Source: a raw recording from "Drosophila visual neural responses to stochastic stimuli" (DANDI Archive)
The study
The authors altered ion channel expression in, or blocked synaptic output from, single cell types of the fly motion-detection circuit, to ask how input timing sets the speed tuning of direction-selective T4 (light-edge) and T5 (dark-edge) cells.

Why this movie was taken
It is one of many recordings of T4/T5 activity in manipulated and control flies, not chosen for its content. By its label (T4T5_GC6f_TNT) this female is a genetic control: tetanus toxin transgene, no target cell type. Optic lobe of a living fly, two-photon, 930 nm excitation; GCaMP6f in T4/T5 brightens as calcium rises. Left: fluorescence, fixed contrast. Right: dF/F against each pixel's 25th percentile in the clip, black -67.4% to white +439.0%. 195 frames, 0-59.69 s, about 0.31 s apart, each averaging 4 raw frames (1-780 of 12762), so faster changes are blurred; times assume 13 Hz (a 3 Hz header is taken as an error). 1 px smoothing, enlarged 2x. Scale and orientation unknown. Frames appear already motion-corrected: black margins and jumps may remain, and 22 raw frames were moved back. Bleaching is uncorrected. The session used visual stimuli, but what was shown and when is not stored; stripes or uniform flicker are probably stray stimulus light.

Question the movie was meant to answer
Does T4/T5 calcium signal change during this minute in a control fly, and if so where and when?

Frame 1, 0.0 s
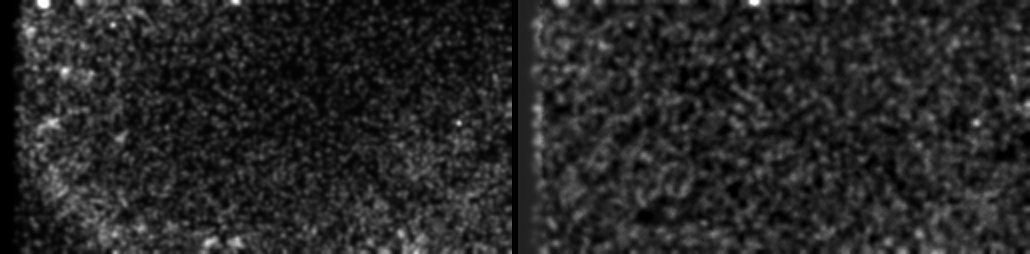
T4 and T5 neurons are the fly's first strongly direction-selective cells along the motion pathway. From other work, T4 dendrites in the medulla compare light-edge inputs from neighbouring points in the eye, and T5 dendrites in the lobula do the same for dark edges. The inputs differ in timing and sign, so motion in the preferred direction drives depolarization and calcium entry, and both types send axons into four direction-tuned layers of the lobula plate. Tetanus toxin would silence a chosen input by cleaving synaptobrevin, but this control carries the transgene without a target cell type, so its input synapses should be working and its responses serve as the reference.

At this moment the T4/T5 cells show no clear collective calcium response. GCaMP6f is dim, with a faint curved band along one margin of the field and a weaker patch at the opposite lower side, probably labelled neurites or terminals, though the neuropil and layers cannot be identified here. The dF/F map is grainy throughout, without a coherent active patch. Isolated bright points, including the one in the close-up, could be small active processes, but one frame cannot separate them from photon noise. Low calcium is likely, though weak activity could hide in this noise.

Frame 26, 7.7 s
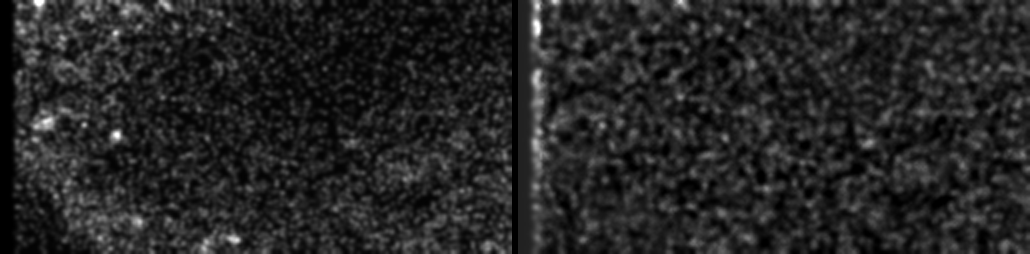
The T4/T5 population makes one brief calcium rise as the recording opens, then stays near rest to 7.7 s. The weaker patch opposite the curved band brightens by 0.3 s, when its GCaMP6f signal above background is nearly double its later resting level. It is still raised at 0.9 s and fades by about 1.5-2 s. The band hardly changes, and the lift outlasts a single frame, so it is probably calcium in the processes there. What drives it is unknown: it could be a response to scanning or a stimulus starting, the tail of earlier motion, or a settling of focus. The patch shows no clear advance.

The strong dF/F strip along the margin beside the curved band is not calcium: it follows the registration border as the tissue shifts. Several bright points within and near the band recur, so they are real structures rather than photon noise, whereas the isolated point in the weaker patch at 0 s does not recur. The quiet that follows fits an absent or non-preferred stimulus, although weak activity could still be hidden in the noise.

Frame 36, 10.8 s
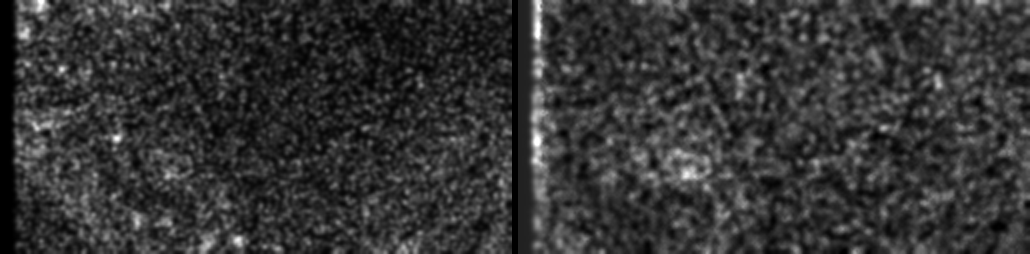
A small group of T4/T5 processes is starting a calcium rise just inside the curved band. It is already a compact focus at 10.5 s, beside the bright point there, and by 10.8 s the peak has moved farther from the band and toward the lower edge, with a faint match in raw GCaMP6f. The region was near baseline until about 9.2 s. Because the focus lasts two frames and moves while the bright point stays put, a calcium rise passing between neighbouring arbors is more likely than noise or a cell body coming into focus.

A second, slower change has a different source. From about 8.5 s the whole field brightens by nearly the same amount, including the unlabelled corner outside the band, so this is probably stray light from the stimulus screen rather than calcium or movement in depth. If so, the screen is growing brighter step by step, as when a light edge advances across it. T4 cells, which prefer light edges, would then be the likelier source of the focus.

The single bright spot at 9.2 s is gone by 9.8 s and is probably noise.

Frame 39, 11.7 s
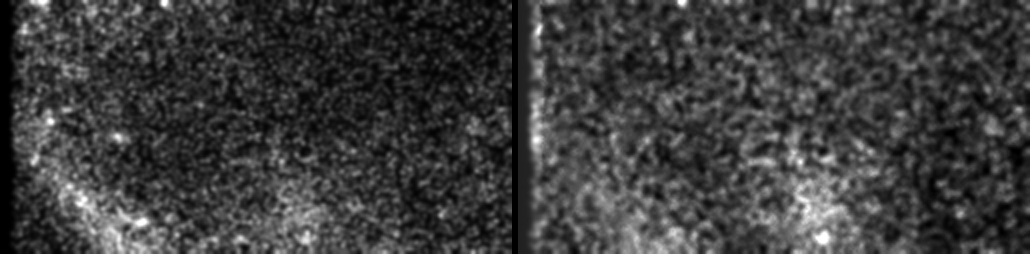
T4/T5 processes are now activated in sequence, which makes a real calcium response much more likely than at 10.8 s. The patch just inside the curved band does not persist in place: the dF/F peak advances stepwise through 11.1 and 11.4 s, away from the band and toward the lower edge, while the sites it started from fade. A second rise enters the band where it meets the margin at 11.1 s and then spreads down the band, with raw GCaMP6f brightening to match.

The two rises travel in roughly the same direction while the bright point inside the band barely shifts, which argues against sideways motion and a cell body entering focus. The field-wide background keeps climbing at the same time, so the screen is probably still brightening as the fronts advance.

A light edge crossing a retinotopic map would produce both, each column raising calcium briefly as its piece of the eye is stimulated, and would make T4 the likelier source. The two fronts are probably separate arbors or neuropils viewing the same edge, though the stimulus itself is not recorded.

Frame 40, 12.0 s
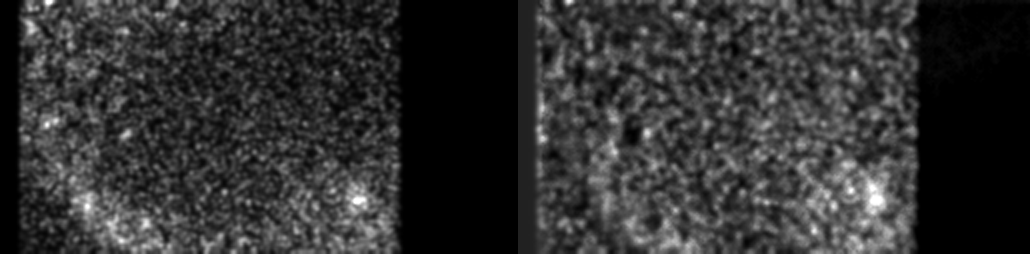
T4/T5 activity has moved on again: the processes that peaked at 11.7 s are fading, and a compact group farther from the curved band is now strongly active, bright in both raw GCaMP6f and dF/F. Registration has cut off the far side of the field, so activity there is unseen. The point inside the band shifts only slightly, leaving a dark and bright pair in dF/F, while the active focus moves several times farther. Sideways drift alone therefore cannot explain the change, although depth change during the larger correction could contribute.

The dF/F rise along the band has weakened, so both responses look brief at each site. This still fits a stimulus crossing a retinotopic map, with calcium rising and decaying column by column. The earlier course toward the lower edge now needs amending, since this step turns back from that edge. A curved layer, or separate arbors peaking in turn, could explain the bend. The intense core is probably a bouton or neurite cluster.

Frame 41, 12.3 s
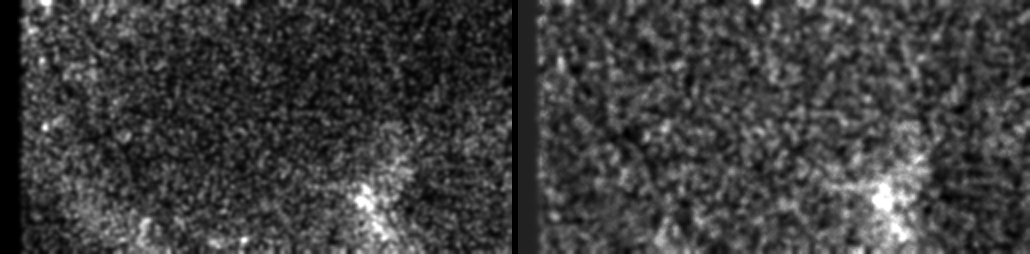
The active T4/T5 group farther from the curved band stays on and recruits its neighbours. The focus seen at 12.0 s remains at nearly the same site but grows into an oblique, branched patch, bright in both raw GCaMP6f and dF/F, reaching toward the lower edge and up away from it. Its sharp far side cannot be read as the limit of the response, because it falls where registration had cut the field and part of the signal beyond is still missing. The band has dimmed further.

Calcium is probably high in several adjoining arbors or terminals at once, as when a stimulus reaches a group of neighbouring columns. GCaMP6f's decay would also keep recently active sites bright.

The rise spreads around one site here, so this step alone adds little to the column-by-column progression. The point inside the band is fainter and slightly displaced, as expected when frames with different corrections are averaged, so incomplete alignment may contribute to the patch's new shape. The uniform background is still rising, so the screen is probably still brightening.

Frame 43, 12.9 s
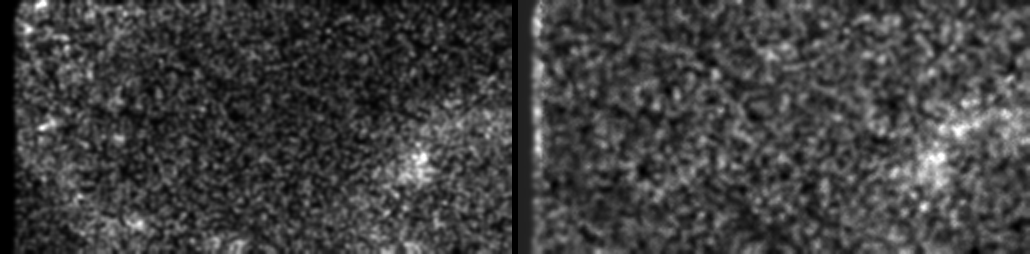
The calcium rise in T4/T5 processes has resumed its advance, moving away from the lower edge and farther from the curved band. By 12.6 s the intense core has left its 12.3 s site, and a new compact group is active beyond it, with a diffuse trail behind. By 12.9 s that group is still active but dimmer, the trail has largely faded, and an oblique strip of processes has brightened ahead of it in both raw GCaMP6f and dF/F, reaching the far margin. The registration cut had hidden part of this tissue, but the core's own step from 12.6 to 12.9 s lies in fully visible field.

The point inside the band moves far less than the active focus, so sideways drift cannot explain the step. Since 10.5 s the focus has crossed a little over half the width of the field in about 2.4 s, while the background light climbed throughout. Sequential recruitment along a retinotopic layer, probably by an advancing light edge, regains support. Each site fades within roughly half a second, plausible for brief activation reported by GCaMP6f.

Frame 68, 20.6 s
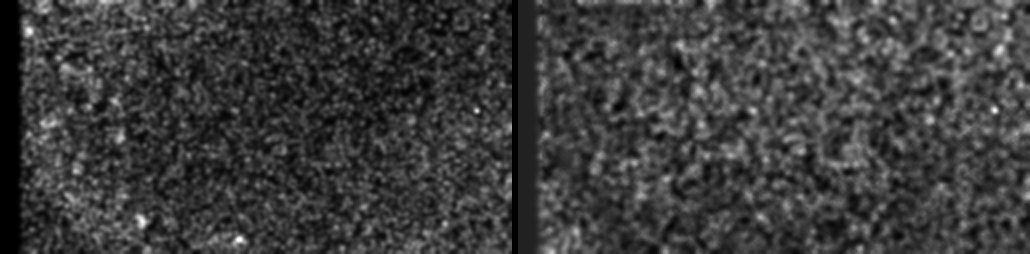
The T4/T5 processes have returned nearly to rest, so the activation was a brief episode rather than a lasting change in calcium. The compact group and the strip ahead of it, both bright at 12.9 s, are largely gone by 14.2 s. A weak calcium lift stays at the far margin through about 15 s, where the advance left the field, and then declines slowly, remaining slightly above its earlier level until about 19-20 s. No new front appears through 20.6 s.

The field-wide background reaches a plateau at about 14-15 s and stays high. The light edge has therefore probably finished crossing and the screen remains bright, yet the processes fall quiet. This fits T4/T5 cells, which signal moving edges rather than steady light level. Bright points along and inside the curved band are still visible at 20.6 s, so gross loss of focus is an unlikely cause of the fading. Calcium was probably cleared as GCaMP6f released it. The sharp points near the far margin at 18.2 and 20.6 s occupy different sites and are probably noise.

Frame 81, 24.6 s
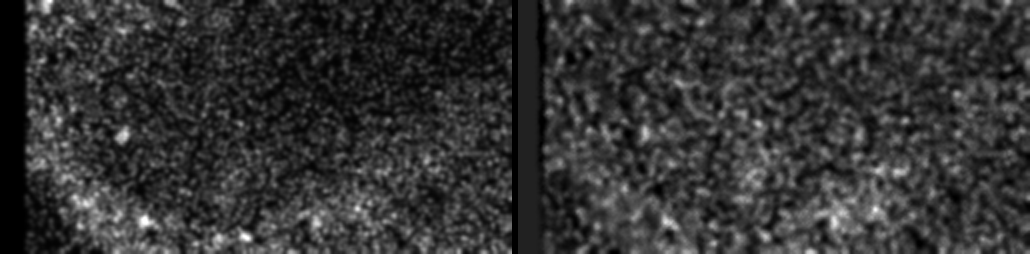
T4/T5 processes go through a second, weaker sequential activation that resembles the episode at 10.5-12.9 s. It appears just inside the curved band at 23.1 s, and by 23.4 s an oblique group there reaches toward the lower edge. By 24.0 s the upper part has faded, and the rise centres on the lower edge. By 24.6 s a new group is active farther from the band, in both raw GCaMP6f and dF/F. The band joins in from 23.7 s, starting where it meets the margin and spreading down, and at its peak roughly doubles its signal above background.

The bright point inside the band barely moves, and the same bent course recurs at a similar pace, about 12.6 s later. This time the field-wide background has been falling since about 21 s, so the screen is probably darkening. A dark edge taking the same path as the earlier light edge would fit, and would make T5 the likelier source.

Earlier, from 21.2 to 22.8 s, a patch toward the far margin brightens without advancing clearly. It is probably a local T4/T5 calcium rise as the screen begins to darken.

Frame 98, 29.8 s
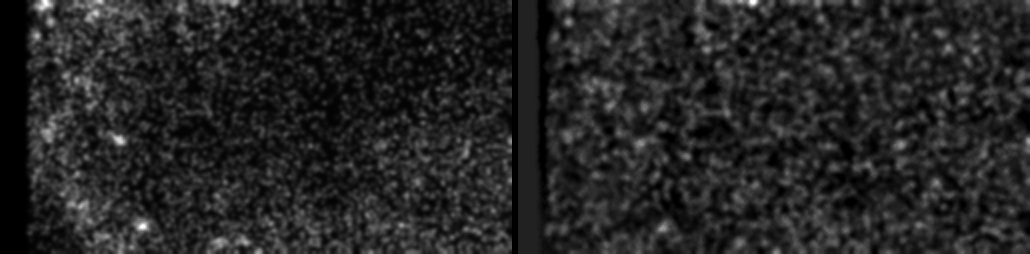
T4/T5 processes complete the second activation and return to rest. By 25.5 s the group active at 24.6 s has dimmed, and a broader, weaker calcium rise lies beyond it toward the far margin, in both raw GCaMP6f and dF/F. A faint remnant persists near that margin at 26.5 s; by 28.0 s dF/F is back in the noise, and it stays there through 29.8 s.

The second episode therefore also ends toward the far margin, as the first did, but more diffusely. This fits the same columns being driven in the same order, with the weak tail reflecting the last columns' input plus calcium clearance and GCaMP6f decay.

The background light reaches its low level by about 26 s, soon after the front fades, and holds it. The screen has probably finished darkening, and the processes are as quiet in steady dark as they were in steady light. The point inside the band varies in brightness from frame to frame outside episodes as well as during them, so its dimming at 25.5 s is no evidence that depth movement accompanies the response.

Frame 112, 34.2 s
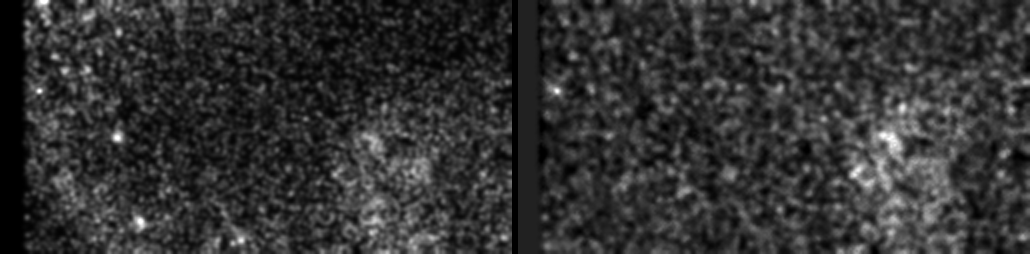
A group of T4/T5 processes toward the far margin now shows a calcium rise, after about seven seconds near rest. The tissue there stays close to baseline through 33.2 s, lifts faintly at 33.5 s, then brightens clearly by 33.8-34.2 s in both raw GCaMP6f and dF/F. The rise is broad, with brighter patches and curved strands at its near edge, probably several adjoining arbors or terminals active together. Its peak already lies nearer the band at 34.2 s than at 33.8 s.

This begins where the two earlier episodes ended, with no front yet just inside the band, so it is not a simple repeat of their start. The field-wide background has begun to climb again from about 33 s, as it did before the first episode. The screen is probably brightening once more, and a light edge entering from the opposite side would reach these columns first. T4 cells would again be the likelier source.

The two bright points near the band hold their places, arguing against sideways drift. Structures newly visible elsewhere are explained at least partly by the stray light.

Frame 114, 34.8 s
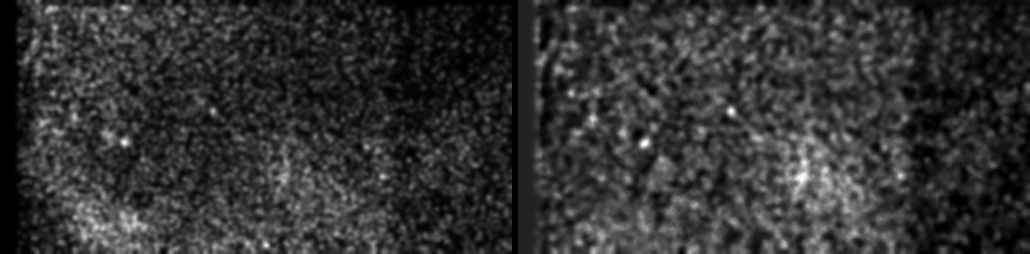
The active T4/T5 group shifts toward the band, opposite to the outward course of the first two episodes. The compact bright sites of 34.2 s lose contrast by 34.5 s as the calcium rise becomes broader, and by 34.8 s the strongest dF/F lies well nearer the band, with raw GCaMP6f brightening to match. Neighbouring columns are probably being recruited in reverse order, as when a stimulus crosses the eye the other way. That supports my suggestion of motion entering from another side, though direction-tuned layers cannot be told apart here.

The band's lower part is active too by 34.8 s, at about twice its resting signal once the rising background is allowed for, so a second site is joining.

Registration sets one limit: a straight-edged loss of signal at the far margin at 34.8 s means the apparent silence there is not calcium clearance. The active patch lies well inside that cut and moves many times farther than the point inside the band, so misalignment cannot account for the shift, although it may blur the patch. The lower bright point gives way to the active band beside it.

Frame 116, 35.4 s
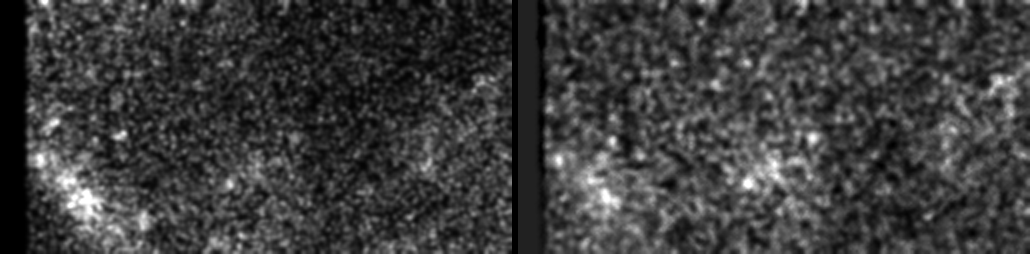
T4/T5 processes reach a sharp calcium peak in two places at once, and the outer one moves on within about 0.3 s. At 35.1 s the group farther from the band becomes an intense, branched cluster, and the lower band brightens strongly in both raw GCaMP6f and dF/F. By 35.4 s that site has lost roughly 60% of its rise and the strongest remaining activity lies nearer the band, while the band stays active but narrower and dimmer.

The band is clearly carrying calcium, as at 34.8 s. Paired activity also occurred in the first two episodes, so separate arbors or neuropils probably share the stimulus. The continued shift toward the band supports reverse recruitment.

The cluster's fall need not involve a depth change. GCaMP6f and its relatives lose signal at about 1-5 per second at 20 °C (PMC5138832), and a drop of this size in 0.3 s is within that range for a front that has passed. The point inside the band smears at 35.1 s, then sharpens nearly in place. The faint far-margin strip at 35.4 s could be tissue restored by registration rather than new activity.

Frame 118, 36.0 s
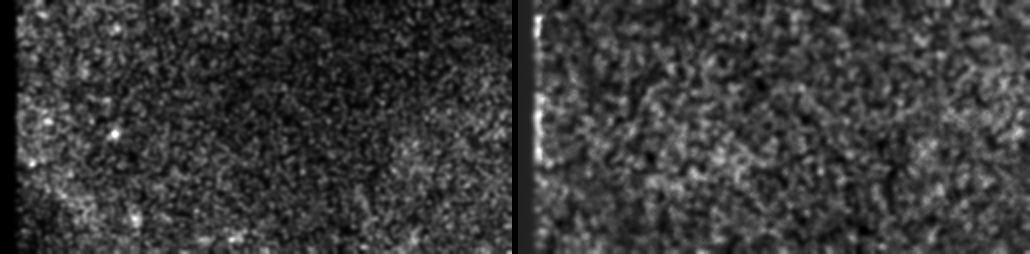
The third T4/T5 activation runs inward and then collapses. At 35.7 s the calcium rise farther from the band becomes an oblique chain of processes whose near end lies closer to the band than at 35.4 s. By 36.0 s only a faint lift remains, slightly nearer still. Along the band, the lower peak fades as dF/F rises farther up, where the band meets the margin; in the first episode that rise entered there and spread down.

Both courses are thus reversed, which strengthens the case I made at 34.8 s: the same retinotopic columns are probably recruited in opposite order, as by an edge crossing the eye the other way. The background light is still rising, as in the first episode, so both passes were probably light edges. Differently tuned T4 subtypes could carry them, but cannot be separated here.

The point inside the band blurs at 35.7 s and is sharp at 36.0 s, almost in place. Loss of focus therefore does not explain the final fading; the front has more likely passed the last of these columns. The bright dF/F line at the margin is a registration border.

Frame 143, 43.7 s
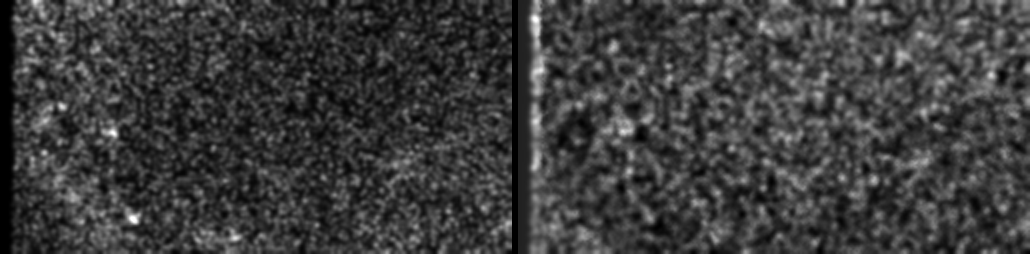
T4/T5 processes return to rest after the third activation, and no new front appears through 43.7 s. The faint calcium lift left near the band at 36.0 s has sunk into the noise by 37.2 s, and dF/F stays grainy from then on. The field-wide background levels off at about 37-38 s and stays high, as it did after the first episode, so the light edge has probably finished crossing. The screen is apparently still bright but nothing moves on it, and T4/T5 calcium is back at baseline.

The point inside the band dims at 38.5 s and is bright again at 40.0 s, yet no active patch appears. Such dimming is therefore not specific to activations, and small focus changes alone need not create a front. The dark-bright pair beside it at 43.7 s is a slight shift, and the lone spot toward the far margin at 41.2 s is probably noise.

First responses have come about 10-13 s apart, and the background has changed level about every 12 s, so this silence does not break that rhythm.

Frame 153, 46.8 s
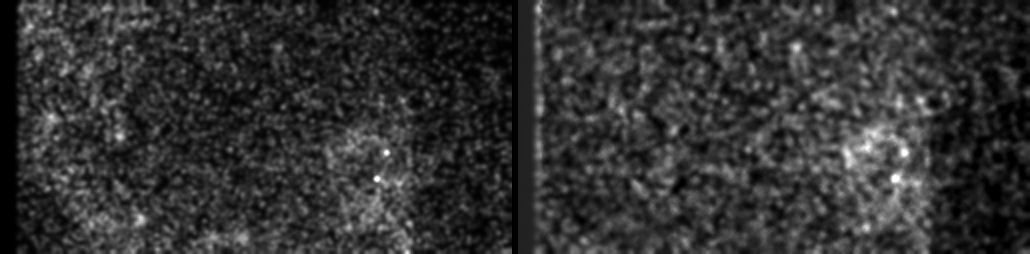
A fourth T4/T5 activation is under way, beginning toward the far margin as the third did. The population stays near rest through 45.2 s. A faint calcium rise appears there at 45.8 s, broadens at 46.2 s, and by 46.8 s is a clear patch in both raw GCaMP6f and dF/F, with no matching front beside the band.

The patch's near edge moves toward the band while the point inside the band hardly shifts, so sideways drift is an unlikely cause. Neighbouring columns are probably being recruited inward again, about 12 s after the third activation began. The field-wide background has started to fall since about 45 s, so the screen is probably darkening this time. A dark edge following the path of the last light edge would fit, and would make T5 the likelier source.

The patch's sharp outer edge at 46.8 s is where registration cuts the signal, so calcium beyond it is underestimated and the inward shift exaggerated. The two intense spots could be active boutons, but one frame cannot exclude noise.

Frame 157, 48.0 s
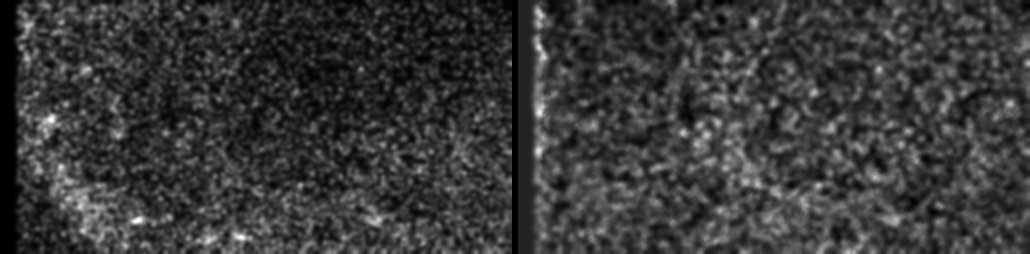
The fourth T4/T5 activation moves inward again, but it weakens and spreads instead of reaching the sharp peak of the third. By 47.1 s the compact patch has become a broad calcium rise. By 47.4 s its centre lies closer to the band, and by 47.7-48.0 s a faint, patchy dF/F lift remains, closer still and just inside the band. At 48.0 s the lower band brightens as well, to about twice its resting signal once the falling background is allowed for. The outer group and the band are therefore active together again, as in the earlier episodes.

The far tissue is fully visible again at 48.0 s and near baseline, so its columns have probably cleared their calcium. Because the registration cut persists in part until 47.7 s, the exact course is uncertain.

This repeats the third activation's inward order at a similar pace while the background light falls, which supports a dark edge driving the same columns in the same sequence. Its weakness could reflect a weaker response to dark than to light edges here, adaptation, or trial variation. The two intense spots of 46.8 s do not persist and were probably noise.

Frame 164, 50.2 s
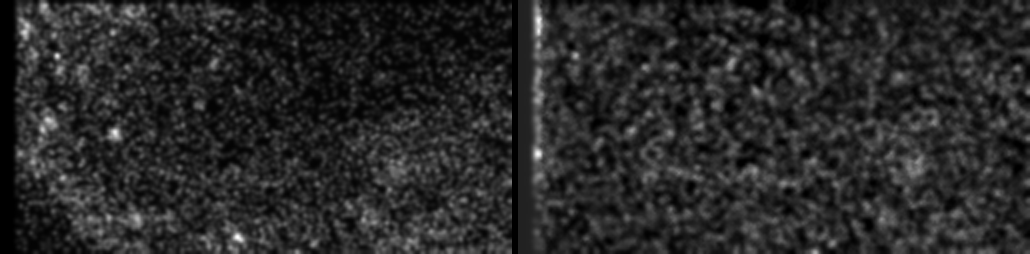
The fourth T4/T5 activation ends at the band, running up it and then fading. The band's calcium peak lies in its lower part at 48.0 s, farther up at 48.3 s and where the band meets the margin by 48.6 s, the same reversed order as in the third episode. Just inside the band the faint, patchy lift left at 48.0 s lingers at nearly the same place through 48.6 s, is barely traceable at 49.2 s and is back in the noise by 49.5 s. Inward recruitment has therefore probably run its course, and the remainder is calcium clearance with GCaMP6f decay. The population returns to rest, as after the earlier episodes.

The background light falls with the fading front and is near its low level by about 50 s, so the dark edge has probably crossed the screen. The point inside the band is sharp from 48.3 s while the lift persists, so recovery of focus alone does not abolish it.

At 50.2 s a faint patch toward the far margin appears in both raw GCaMP6f and dF/F. It could be weak local T4/T5 activity, but this tissue already stands out at rest, and one frame cannot exclude a focus change.

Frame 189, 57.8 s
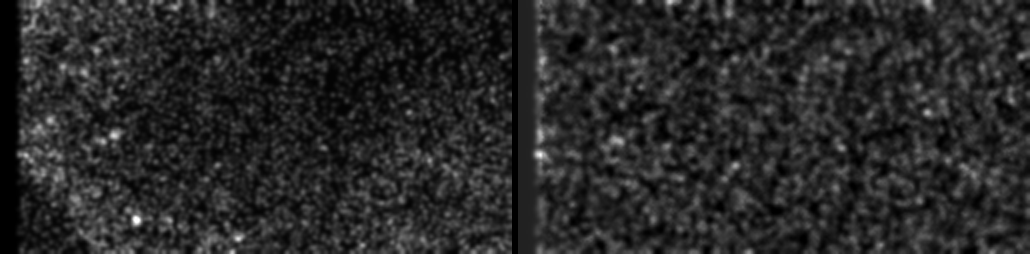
T4/T5 processes stay near their resting calcium level after the fourth activation, and no new front appears through 57.8 s. The faint patch toward the far margin at 50.2 s is already indistinct in dF/F by 51.4 s, so it was at most a brief, weak calcium rise and may have been a focus change. The field-wide background stays at its low level until about 56-57 s, so the screen is probably dark and unmoving for most of this time.

The point inside the band dims at 54.2 and 55.4 s, sharpens at 56.6 s and dims again by 57.8 s, while the tissue farther out stays in the noise. This again shows that small focus changes alone need not produce a travelling patch, which supports calcium as the main source of the earlier sweeps. The small dF/F spots beside that point probably reflect slight movement.

By 57.8 s the background has just begun to rise, much as it did a little before the first and third activations. Another light edge has probably started across the screen, so the silence of the T4/T5 processes need not last.

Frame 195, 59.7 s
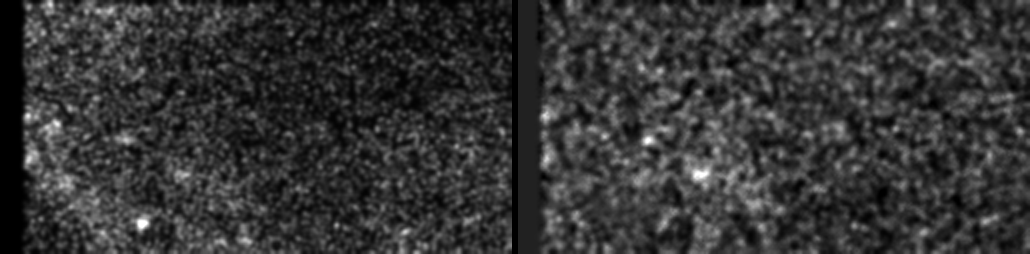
A fifth T4/T5 activation is starting just inside the curved band, so the silence at 57.8 s was only a gap. The tissue stays near rest through 58.8 s, lifts faintly beside the point inside the band at 59.1 s, and by 59.4 s has a calcium focus farther from the band and toward the lower edge. At 59.7 s that focus is stronger in dF/F, with a weaker match in raw GCaMP6f and a faint lift below it, and the band begins to brighten near the margin.

This resembles the first two episodes, so the same columns are probably being recruited outward again. The broad dF/F lift is the field-wide background rising, as in the first episode, so a light edge, and T4, are the likelier source. Onsets are only roughly 10-13 s apart, and the recording stops before the course is clear. From 59.4 to 59.7 s the focus moves little more than the point inside the band, so that last step is mostly drift.

Over this minute, then, calcium rises in brief, ordered episodes that keep time with probable light and dark edges, as expected if the T4/T5 inputs still work.

